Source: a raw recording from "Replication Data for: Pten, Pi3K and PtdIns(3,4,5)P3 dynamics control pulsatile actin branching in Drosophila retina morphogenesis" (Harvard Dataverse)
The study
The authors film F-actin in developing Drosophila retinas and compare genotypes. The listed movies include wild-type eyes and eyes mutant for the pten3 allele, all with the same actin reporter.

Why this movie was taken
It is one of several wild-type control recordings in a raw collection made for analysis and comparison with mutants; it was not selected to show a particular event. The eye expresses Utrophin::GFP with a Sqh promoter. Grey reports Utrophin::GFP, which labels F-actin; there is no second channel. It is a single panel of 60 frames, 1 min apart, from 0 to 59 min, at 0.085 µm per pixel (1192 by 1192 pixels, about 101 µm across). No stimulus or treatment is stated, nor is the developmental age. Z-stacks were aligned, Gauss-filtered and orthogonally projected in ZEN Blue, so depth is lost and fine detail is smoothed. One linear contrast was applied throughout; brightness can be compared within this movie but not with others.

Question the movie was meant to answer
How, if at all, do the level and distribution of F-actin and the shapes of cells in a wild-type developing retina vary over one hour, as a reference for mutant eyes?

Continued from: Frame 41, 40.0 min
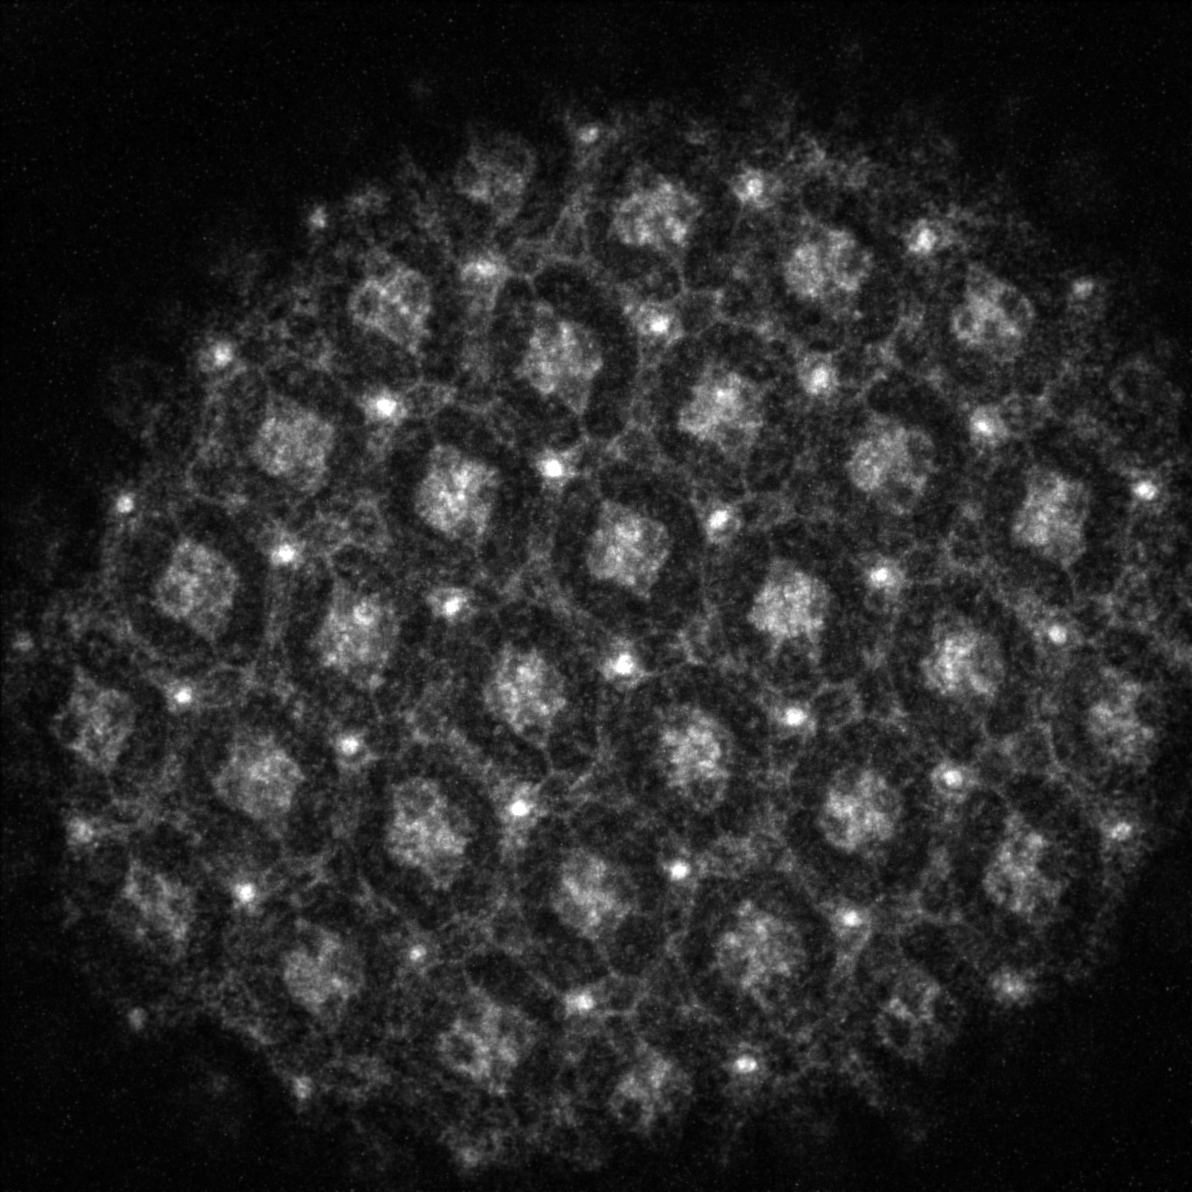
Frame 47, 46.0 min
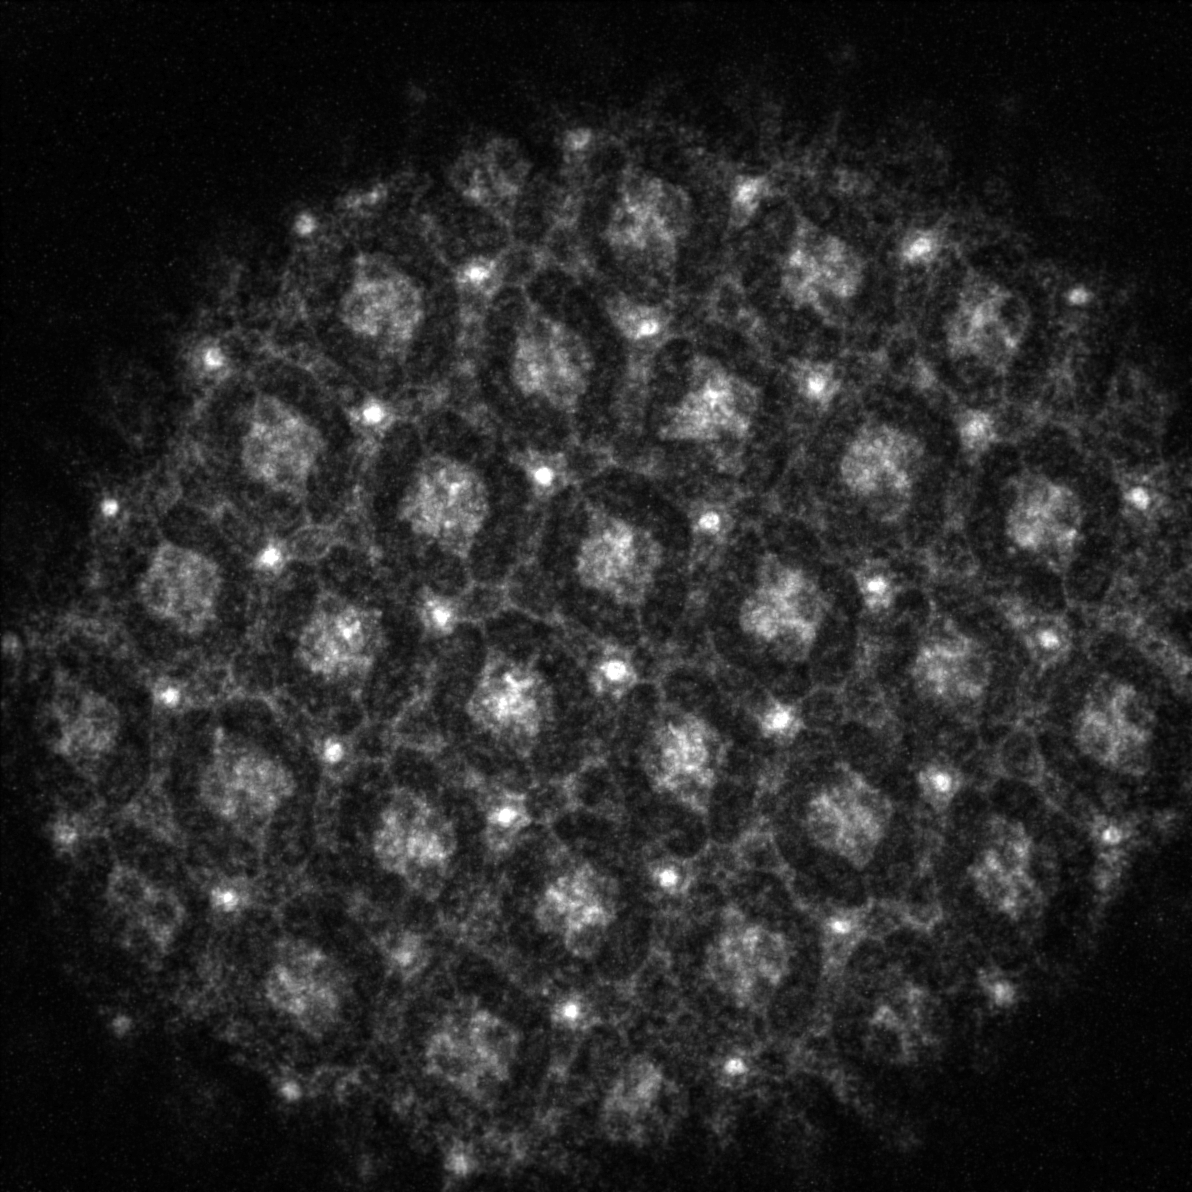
The retina keeps remodelling actin inside a fixed cell arrangement: each ommatidium, bristle group and primary-cell ring keeps its neighbours. The array drifts about 1 µm, slightly more on the left than on the right. The difference is small here, but it adds to a slow separation that has been building for most of the recording: the ommatidia now lie about 2 to 3% farther apart along one axis than at the start and about 1% along the other. Because it accumulates gradually and did not jump when the captured depth changed, real spreading, flattening or tilting of the curved eye is more likely than a depth effect.

Cone-region F-actin gives no net trend. A few central groups regain bright internal strands by 44 to 46 min, and one keeps a small bright loop through most of the interval, while groups at the left and lower-left rim fade or hollow further. The loop's persistence suggests a real structure, possibly cone-cell contacts or photoreceptor apical actin, although projection cannot say which.

Lattice-cell contacts and primary-cell borders remain traceable, as expected if the junctional level is still captured. Their mesh brightens and thins between minutes without a clear contraction cycle. Most bristle foci stay compact and single, so none of the earlier doublings has led to a lasting split.

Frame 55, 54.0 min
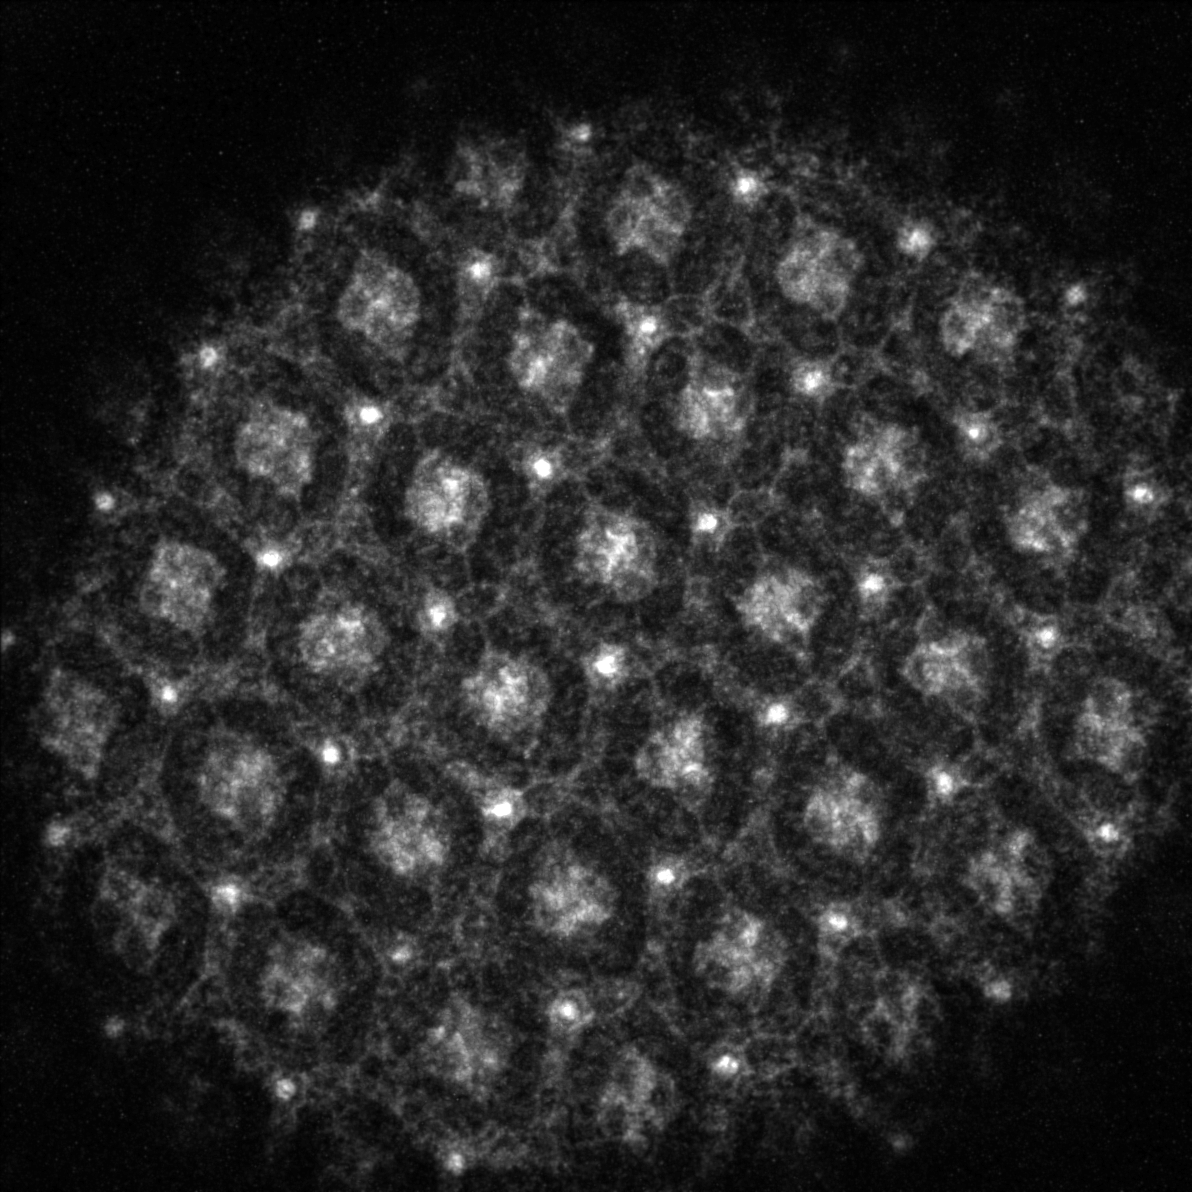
The wild-type retina still remodels actin without exchanging cells: ommatidia, bristle groups and primary pigment cells keep their neighbours, and most move less than 1 µm.

The clearest local event surrounds one bristle group above the centre. From about 48 min the lattice cells that meet it become denser, and by 50 to 52 min actin-rich arms spread from the bristle focus along the adjoining lattice edges; they thin again by 54 min while the focus itself stays compact. A rise and fall within minutes, limited to the cells around one vertex, fits a local actin pulse, though its contractile effect is not measured.

Within cone-cell regions F-actin redistributes with little net change. The far-left, left and lower-left rim groups stay near the lower levels they had at 46 min. Their small actin-poor compartments, probably single cone cells, sharpen and blur from minute to minute but keep their places. An angular group above the centre is rounder by 48 to 49 min, and bright internal strands reshape in several groups within a minute or two. That speed is compatible with actin turnover, but small depth shifts through cone cells and photoreceptors could produce the same patterns.

Elsewhere, lattice-cell contacts remain traceable and their mesh fluctuates, again without a clear contraction cycle.

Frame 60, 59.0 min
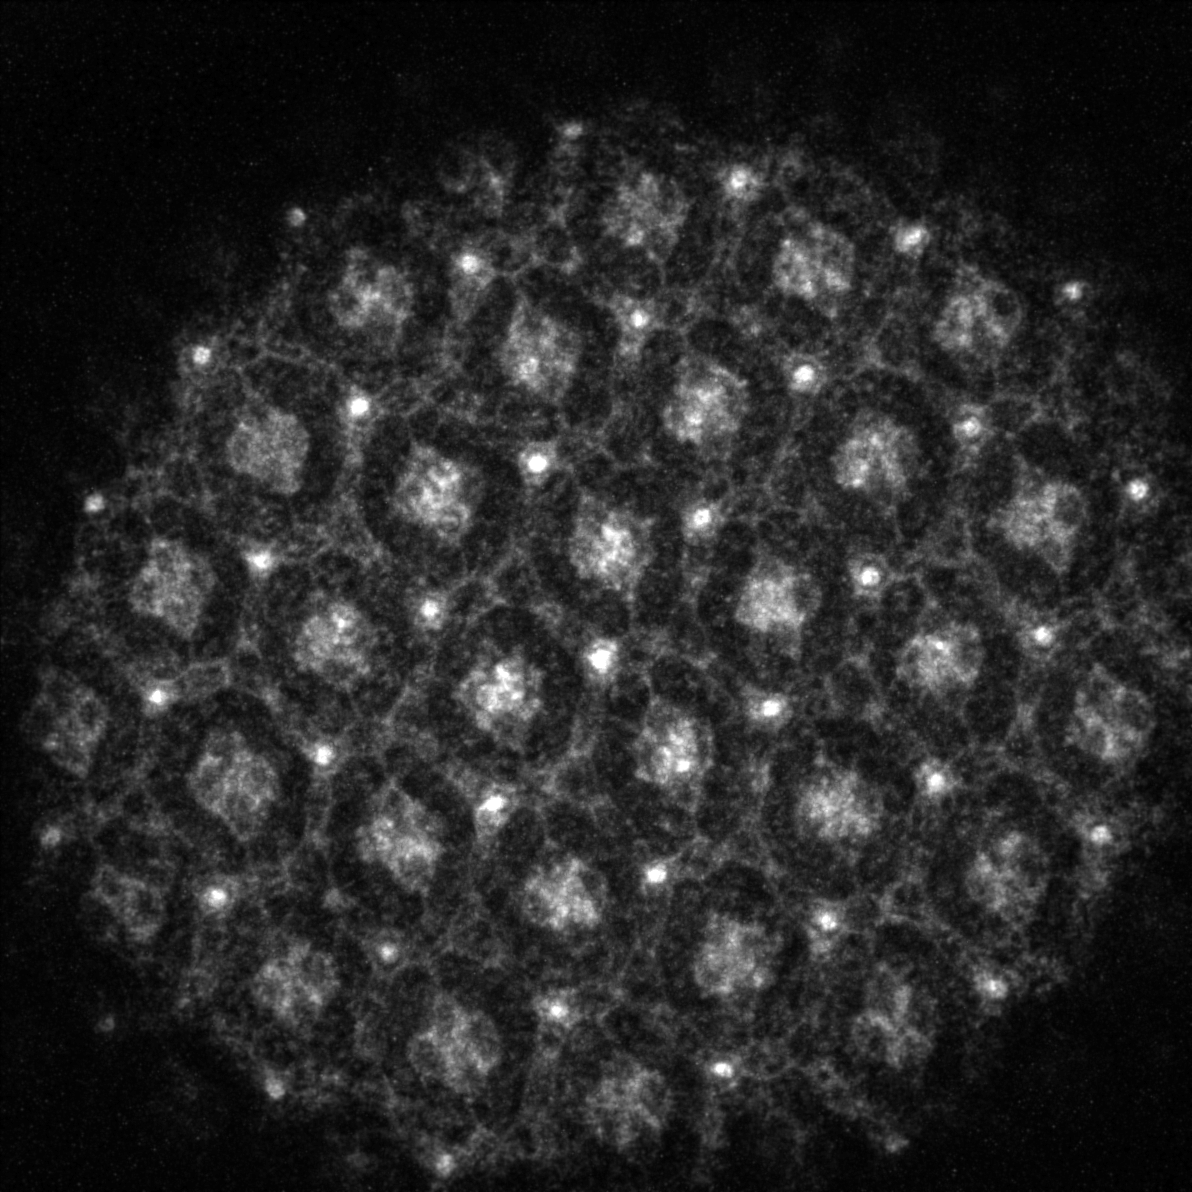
The wild-type retina ends the hour with its cell pattern intact and its actin still remodelling. Ommatidia, bristle groups and primary pigment cells keep their neighbours and mostly shift by less than 1 µm.

Central cone-cell regions keep a steady level of dense actin while their bright internal strands re-form from minute to minute. At the left side of the rim, signal falls: the upper-left group fades from about 55 min and ends as a faint outline, and the far-left group also dims. Local actin turnover probably contributes in the centre, though changing capture depth remains the better explanation at the curved rim. Some bristle foci lengthen briefly without splitting, and the lattice mesh varies without a clear contraction cycle.

As a wild-type reference, this hour shows stable tissue architecture. Average lattice actin is level from start to end, yet patches 1 to 2 µm wide rise and fall by roughly a tenth or more and fade within about four minutes, independently of lattice only 3 µm away. Depth shifts would change whole regions together, so these are probably local actin pulses. Cone-region actin instead falls twice in common and partly recovers, following capture depth. Measuring contact lengths and apical areas would be needed to link the pulses to contraction, and only pten3 recordings can show whether Pten changes them.

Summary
This wild-type retina, probably pupal, holds a fixed cell arrangement while its F-actin keeps changing. Each ommatidium has an F-actin-rich cone-cell region ringed by two actin-poor primary pigment cells. The shared lattice carries a finer mesh and is one cell wide along its edges, and intense foci at alternate corners are probably bristle groups. In other work, primary cells fill with actin cables from about 32–33 h after puparium formation (PMC12848579), so this eye is probably younger, if this reporter shows them.

From 0 to 59 min no cell in the captured area visibly exchanged neighbours, divided or died. Cone-region strands reshaped within minutes. Small lattice patches brightened and thinned within about four minutes; one beside a bristle peaked at 15–16 min and was gone by 18 min, and another spread around a bristle at about 48–54 min. Three bristle groups were double for a time, at about 0–10, 15–23 and 21–37 min, and each became single.

Signal from rim and central cone-cell regions fell together in two single-minute steps, at 3–4 and 38–39 min. It recovered slowly after the first and little after the second, and several upper-edge ommatidia stayed faint or absent. Average lattice actin did not follow, so a capture-depth shift on a curved eye explains this better than actin loss. Drift added up to about 2–5 µm, largest on the left.

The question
Partly answered. The distribution is stable: strong in cone-cell regions and bristle groups, weak in primary cells, and a fine mesh in the lattice. Average lattice F-actin stays level for the hour, with local fluctuations of about 12%. Cone-region level cannot be judged, because its shared falls and recovery follow capture depth.

Cell outlines averaged over several minutes stay in place, but single-minute borders are too noisy to measure. Ommatidial outlines alternate between rounder and more angular, and no contact shows a convincing contraction cycle. Other studies report pulses of apical actomyosin in lattice cells from about 26 h, with contacts that contract and grow (PMC12848579). The local actin rises here fit such pulses, but showing contraction needs segmented contacts, and a Pten effect needs matched mutant recordings.

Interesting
1. The ommatidial array spreads by about 3% along one axis and 1–2% along the other, and neighbouring central ommatidia by about 1.6%. The change is gradual and did not jump at either depth shift, so a more apical view is unlikely to cause it. A second wild-type recording spreads by 1–1.6%. Growth, flattening or swelling of the mounted eye are possible. Confidence is good for the separation and low for its cause. Tracking landmarks in the unprojected stacks would test it.

2. Up to four small actin-poor compartments with bright borders lie at fixed places in each cone-cell region and show best at the rim and after depth shifts. They are very probably the four cone cells, seen when less of the bright core is captured. That core may therefore lie deeper, perhaps in photoreceptor tips. Confidence is good for the cells and low for the core. A junction marker with 3D imaging would decide.

3. Companion foci lie 1.3–2.5 µm from some bristle foci for about 8–16 min, and two of the three episodes began after the first depth shift and ended before the second, so those shifts did not cause them. Some foci also carry a faint ring, as at 59 min right of centre. A shaft within its socket cell, or a pulse in an adjoining lattice cell, could explain them. Confidence is low to moderate. Shaft and socket markers would test it.

